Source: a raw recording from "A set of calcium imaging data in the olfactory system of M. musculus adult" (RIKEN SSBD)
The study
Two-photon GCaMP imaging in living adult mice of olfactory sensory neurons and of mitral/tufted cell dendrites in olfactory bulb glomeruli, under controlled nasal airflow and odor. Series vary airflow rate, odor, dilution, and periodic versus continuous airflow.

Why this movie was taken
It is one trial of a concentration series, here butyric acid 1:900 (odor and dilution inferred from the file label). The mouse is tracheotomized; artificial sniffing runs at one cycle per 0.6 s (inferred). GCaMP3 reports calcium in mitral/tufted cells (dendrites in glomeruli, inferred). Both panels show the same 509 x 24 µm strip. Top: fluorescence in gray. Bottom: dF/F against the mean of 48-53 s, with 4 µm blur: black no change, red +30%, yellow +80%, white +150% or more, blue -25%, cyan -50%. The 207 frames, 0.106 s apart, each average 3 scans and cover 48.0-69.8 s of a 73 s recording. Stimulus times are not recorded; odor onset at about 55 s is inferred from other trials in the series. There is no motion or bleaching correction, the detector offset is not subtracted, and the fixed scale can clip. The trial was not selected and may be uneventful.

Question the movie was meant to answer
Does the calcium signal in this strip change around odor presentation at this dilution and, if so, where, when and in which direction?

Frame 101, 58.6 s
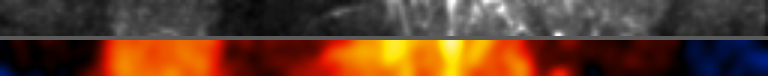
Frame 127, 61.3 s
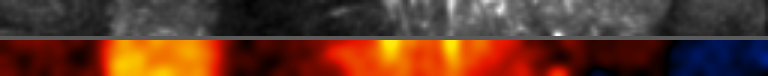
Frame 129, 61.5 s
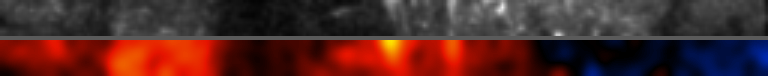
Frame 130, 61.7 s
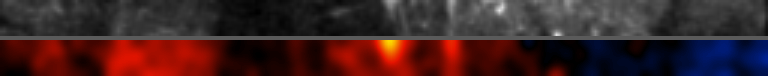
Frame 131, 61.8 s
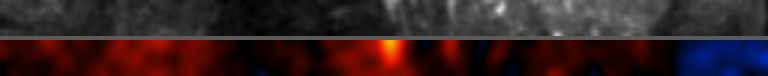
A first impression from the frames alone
A glomerular territory is briefly excited, then falls low and stops following the airflow during odor while its neighbours keep pulsing. Seen: this neuropil rises to about +20% near 56.2 s. From about 57.5 s it sits roughly 5-9% below baseline with almost no 0.6 s pulse, and level and pulse return together after about 64.5 s, some 2.5 s after the strong responders lost their odor signal. Inference: the odor removes an ongoing airflow-driven input after a weak initial excitation. Sensory neuron adaptation, antagonism at the receptor, presynaptic inhibition or lateral inhibition could each do this. Drift or bleaching would dim the territory but not selectively remove its rhythm. Excitation followed by erasure of the airflow signal that outlasts the odor is not explained by the background.

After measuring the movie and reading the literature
Odor silences one airflow-following territory after brief excitation
In a single trial, a patch of mouse olfactory bulb that normally pulses with each puff of nasal air gave one clearly larger pulse when the odor came, then went dim and stopped pulsing for about six seconds, outlasting the odor signal elsewhere by about three seconds, while the patch next to it kept pulsing.

This is one territory in one trial. No repeat, blank trial, sensory-terminal recording or drug test was available, so repeatability and cause are untested.

Before odor, all five territories measured pulse with the artificial airflow at 0.6 s. The one at the far end, beyond a dark curved border, pulses by 8-10% on the linearised gray scale, nearly opposite in phase to the other four. As the odor arrives, at about 55.1 s, its mean rises and one pulse is clearly enlarged, at 56.15 s (+37% against a baseline maximum of 16%). Over two seconds the pulse shrinks and the level falls. From 57.5 to 64.2 s, 10 of 10 cycles are smaller than the smallest of 11 baseline cycles; in the adjacent territory 0 of 10 are. The level lies 6-8% below baseline on the movie's dF/F scale. Level and pulse return together between 64 and 66 s, although many later cycles are still smaller than baseline ones. The first reader's description is right.

Image handling does not explain it. Three-scan averaging weakens this rhythm by 5%, everywhere alike; regressing out movement leaves dip and silence in place; leaked light from the neighbour, at most about 7%, could not cancel the pulse. Nothing is clipped or repeated. All 24 blocks of the territory lose more than half their pulse, 0 of 36 in its neighbour do. A focal shift cannot be wholly excluded with one channel.

Three results narrow the claim. The silent level is at or below the ordinary trough between pulses, so dimming and lost rhythm are probably one thing (inference). After odor, the two strong responders also sink below baseline with small pulses (11 of 12 and 12 of 12 cycles), so silence that outlasts the odor is shared by three of five territories; the far territory differs in being silent already during odor. And the opposite end loses its pulse for two cycles at onset without dimming.

Sensory adaptation or inhibition at the receptor or terminal fits excitation then silence. Inhibition within the bulb is nearly as good: the territory's opposite phase suggests an inhibitory influence, and it is darkest at odor end, when the opposite end brightens.

Suppressed and biphasic mitral/tufted responses are in print; the nearest paper opened is PMC8059884. What is left as new is the near-complete, reversible loss of an airflow rhythm in one territory, seen cycle by cycle. The likely source paper (Iwata 2017) could not be opened and may plot it. I rate this a clear single case of a known kind.

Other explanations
1. Inhibition within the bulb (lateral or feedforward): about 35%. For: T goes silent within about 2.5 s of strong activation nearby; its rhythm is almost opposite in phase to the other four territories (about -90 against +70 to +160 degrees before odor), so periodic inhibition may shape it (inference); L brightens at odor end just as T is lowest. Against: T stays silent 2-3 s after A and B go quiet, and C, next to B, is not suppressed.
2. Motion or focus: about 4%. Regressing out fitted shifts (R2 0.03-0.08) leaves the level at -8.7 to -11.5% (57.5-61.4 s) and -14 to -16% (62-64.5 s), and the pulse at 0.2-1.0%. The tissue pattern is kept at r 0.97 while its gain falls to 0.81. A z shift cannot be fully excluded with one channel.
3. Neighbour light cancelling T's opposite-phase pulse: about 2%. At onset C rises 16.65 units while T rises 1.18, so leakage is at most about 7%; C's pulse of 2.4 units could then remove about 0.2 of T's 1.4-1.6.
4. Bleaching, drift, clipping, repeated frames: under 2%. The level recovers, no saturated or zero pixels in T, no duplicates.
5. Airflow stopped: about 3% as the whole cause. C and L keep the rhythm from 57.5 s.
6. Blood absorption: about 4%. It could give a slow dip but hardly a loss of over 90% of the pulse.
Averaging: the mean of 3 scans weakens a 0.6 s rhythm by only 5%, equally at all times and places. Blurring and cropping are the same throughout and cannot select one territory and period; the 48-69.8 s excerpt limits only the view of full recovery.

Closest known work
NEAREST OPENED: PMC8059884 (passages read), glutamate and calcium imaging of M/T tufts. Same: odor suppression below baseline and biphasic excitatory-then-suppressive responses (glutamate: 7.2% pure, 3.5% biphasic of 748 pairs), attributed to sensory adaptation, receptor inhibition or loss of external tufted drive. Left as new: the near-complete, reversible loss of an airflow rhythm in one territory, resolved cycle by cycle under artificial airflow; not seen in the passages read.
Others opened (passages): PMC6597857, artificial inhalation, clean-air responses and suppression, no lost rhythm; PMC11908152, suppressed M/T glomeruli with more suppression at stronger excitation, no airflow rhythm; PMC13116878, airflow contributes to a basal activity map that allows responses by decrease, maps not rhythm; PMC7378796, sniff-locking without odor; PMC7335155, antagonism in sensory neurons; PMC3610170, sniff-locked M/T signals, not hemodynamic.
Not available: Economo 2016 (PMC6474342), Iwata 2017, Inagaki 2020.

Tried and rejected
Phase-correlation registration failed on an unsupported argument; replaced by a least-squares shift fit and a motion regression, which left the finding unchanged. My first draft said that two or three pulses were enlarged; the cycle count shows one. Also tested and rejected: a residual pulse below noise or at another frequency, choice of region (24/24 blocks), neighbour light, loss of airflow across the strip (C and L), and frame averaging (5% attenuation).

